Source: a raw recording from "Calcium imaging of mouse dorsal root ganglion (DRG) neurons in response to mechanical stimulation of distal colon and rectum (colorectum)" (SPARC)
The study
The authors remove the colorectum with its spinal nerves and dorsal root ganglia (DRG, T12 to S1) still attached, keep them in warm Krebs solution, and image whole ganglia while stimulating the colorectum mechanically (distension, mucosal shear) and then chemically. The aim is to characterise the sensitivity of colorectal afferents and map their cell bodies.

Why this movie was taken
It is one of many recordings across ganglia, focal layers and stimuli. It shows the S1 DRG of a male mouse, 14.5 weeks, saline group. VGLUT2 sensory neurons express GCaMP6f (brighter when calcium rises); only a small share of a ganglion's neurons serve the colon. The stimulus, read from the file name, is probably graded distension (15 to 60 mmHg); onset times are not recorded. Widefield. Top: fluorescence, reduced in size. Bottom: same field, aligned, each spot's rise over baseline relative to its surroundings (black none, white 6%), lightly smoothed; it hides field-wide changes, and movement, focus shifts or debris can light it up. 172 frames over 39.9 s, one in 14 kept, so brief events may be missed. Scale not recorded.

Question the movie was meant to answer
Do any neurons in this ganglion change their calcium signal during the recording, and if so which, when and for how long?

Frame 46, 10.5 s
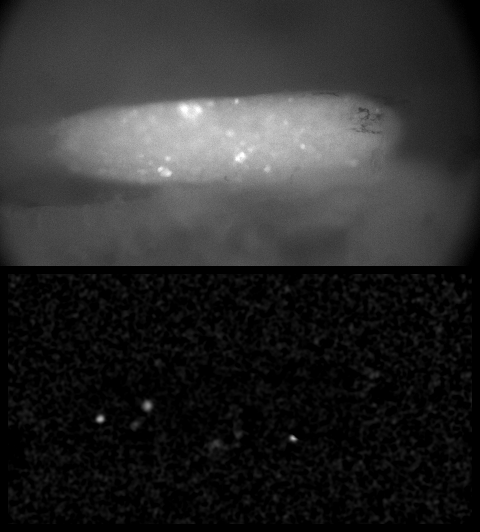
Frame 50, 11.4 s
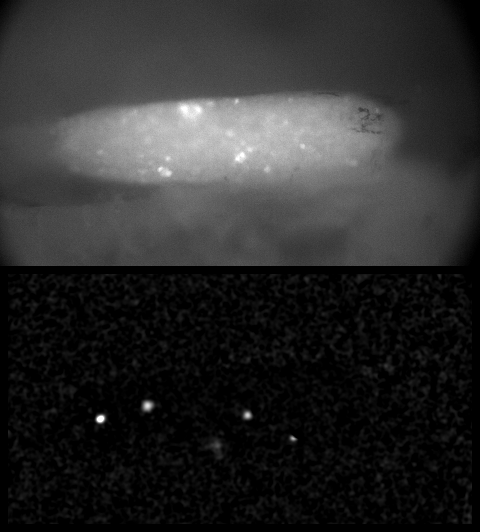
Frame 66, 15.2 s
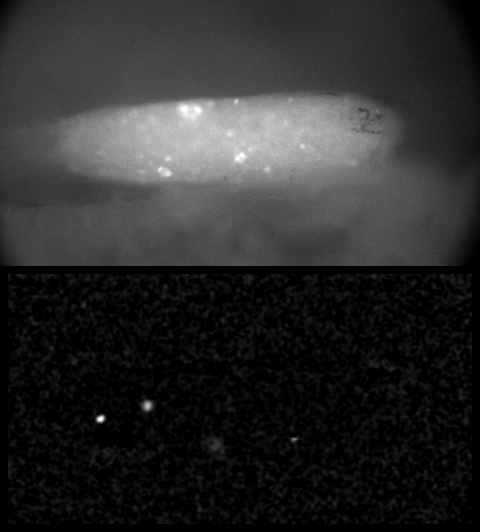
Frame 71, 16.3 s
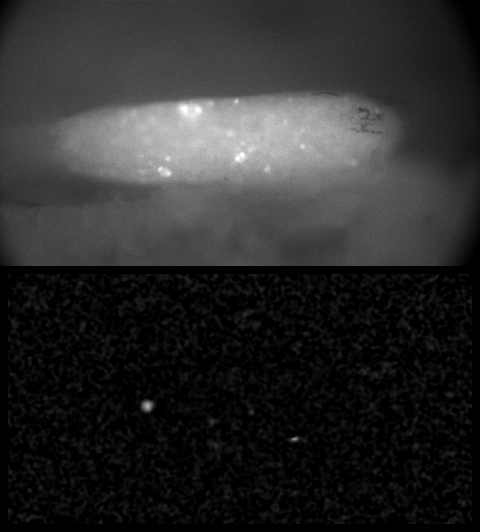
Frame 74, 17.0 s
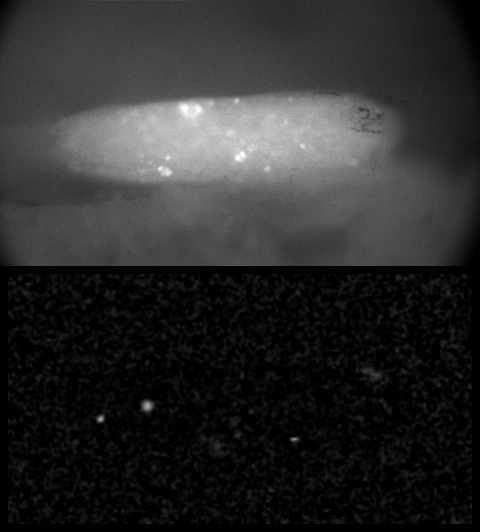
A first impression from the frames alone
The partner loads most to the second putative step, carries it across the gap and barely reloads to larger ones. Seen: the partner rises with the tip neuron at 10.3 s, but it stays raised through the gap near 16 s, when the tip neuron returns to baseline. It fades through the next, larger displacement and rises only slightly during the largest. It also gave two weak, brief rises at 4.4 to 5.4 s and 6.1 to 7.0 s, so it can clear a small load within about a second. Established: somatic calcium reflects both spike rate and clearance, and mitochondria can prolong recovery after a large load. Inference: this looks less like slow pumps alone than after-discharge that outlasts the stimulus, load-dependent mitochondrial release, or strong desensitisation after one response. A cell that responds less as the stimulus grows would be read wrongly by any pressure code that assumes a monotonic rise.

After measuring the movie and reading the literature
One gut neuron stays active between pressure steps
In one recording a colon-sensing nerve cell kept its calcium raised through a pause in gut stretching and answered the stronger stretches less, but the full pattern appeared in none of two further stretch recordings of the same cell, so run-to-run variation, most likely in firing, explains it better than a fixed property, although firing itself was not measured.

Sensory neurons of the colon load with calcium when the gut is stretched and should empty when it relaxes. In this recording one cell near the tapered end of the S1 ganglion breaks that rule: it rises with its neighbour at the second step, then keeps its calcium while the neighbour empties.

The limits come first. Spikes, gut pressure and contractions were not recorded, so why the calcium stays up is untested. Everything concerns one cell in one mouse.

The pixels bear the observation out. Ganglion movement marks steps at about 3.6, 10.1, 16.6 and 23.1 s, matching the published 5-s ascending protocol. Corrected for surroundings, the cell reaches 7.7% in step 2 and holds 6.2±0.2% at the end of the gap, 89% of its late-step level; the tip neuron keeps 11%. It declines through step 3 and reaches only 4.8% in step 4. Surround, control spots, centroid and focus timing do not account for it. The raw panel shows it as well as the derived one, and a 1.5-s plateau spans about six samples, so display and thinning did not create it.

Does it repeat? The full pattern does not, in 0 of 2 other distension movies. Carry-over alone does in one: more than half the signal is kept in 3 of 3 gaps here, 4 of 4 in lyr1_1 and 0 of 3 in lyr3_2. Peaks rise or hold with step number in both other movies. Against that, net rises from the raised floor fall unevenly in lyr1_1, so only lyr3_2 clearly contradicts a declining response. Other cells also bridge gaps: 12 of 30 gaps in four cells keep more than half.

The likeliest reading, at about even odds, is firing that wanes and outlasts the step in some runs. At a matched level the same cell in lyr1_1 can fall to 0.61-0.67 of its value in 1.17 s, against 0.91-0.96 here. But focal layers differ, retention tends to rise with load (rho 0.52, p=0.13), and final decay lengthens with response over the three runs, so slow clearance of large loads remains a serious rival. Wall tone or residual pressure is a third.

Nearest papers opened: the source, which in the parts read does not discuss carry-over, and GCaMP6s work on parvalbumin sensory neurons reporting slow decay and plateaus. What remains new is small: run-dependent carry-over in one soma.

Verdict: the observation is real, the mechanism open, a fixed falling pressure code not supported. In this cell, a single ascending pass would have misranked its pressure response.

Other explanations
1) Load-dependent slow clearance, such as mitochondrial release: about 25%. For: the load trends above; small bumps fade fast. Against: in main a 3.1% load keeps 83% while lyr1_1 at 10.6% keeps 68% and lyr3_2 at 3.0% keeps 45%, so load alone does not set retention; tip tau also lengthens in lyr1_1 (2.5 against 0.6 s), which suggests a shared drive. 
2) Residual pressure or colon contraction: about 15%. For: over 30 gaps in 4 cells and 3 movies, 12 keep more than half, among them tip in lyr1_1 (0.93) and mid in lyr3_2 (1.08). Against: in the main movie tip keeps 10% in the same gap. A local contraction near one ending is untested. 
3) Fixed desensitisation or a falling pressure code: about 6%. For: net rises also fall in lyr1_1. Against: they rise in lyr3_2, and absolute peaks rise or hold in both. Ascending order confounds adaptation, a raised floor and intensity. 
4) Movement, focus, neuropil or overlapping cell: about 4%. Focal layer does confound absolute size between movies.

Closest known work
Nearest in preparation: PMC7991386 (opened), same indicator and steps; classifies by whether a cell responds, with no account of gaps or repeat variability in the parts read. 
Nearest in phenomenon: PMC6709205 (passages opened), GCaMP6s in parvalbumin DRG neurons; decay depends on SERCA and PMCA, mitochondria contribute at large loads, and some transients show a plateau in the decay. Differs in cell type, indicator and electrically evoked trains. 
PMC6513768 (passages opened): same group, 791 lumbosacral colorectal afferents; fluorescence at 8 Hz qualitatively reflects rate. It reports no muscular-mucosal afferents in S1, while this S1 cell answers distension and shear; one cell, not pursued, since stimuli and contraction may be coupled. 
PMC3791392 (passages opened): maintained stretch gives ongoing discharge in rectal afferent endings with muscle paralysed; it does not describe release of stretch in the passages read. 
PMC6288476 (review, not opened). 
Left as new: only one soma carrying calcium between steps in some runs and not others.

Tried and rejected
Neuropil or field drift, focus change, misalignment and an overlapping second cell were tested and do not explain the pattern. Fixed passive decay with no entry in the gap underpredicts for tau 0.8-4 s; a longer or load-dependent tau was not ruled out. Added on review: step times shifted ±0.3 s (retention robust in the main movie), lowest point in the gap in place of its end, level-matched fall rates, load against retention, and net rise over the raised floor. The last weakened my claim that lyr1_1 simply contradicts a declining response. The first centroid calculation failed on zero-valued edge pixels and was redone. Literature searches gave no direct match; weak evidence of absence.

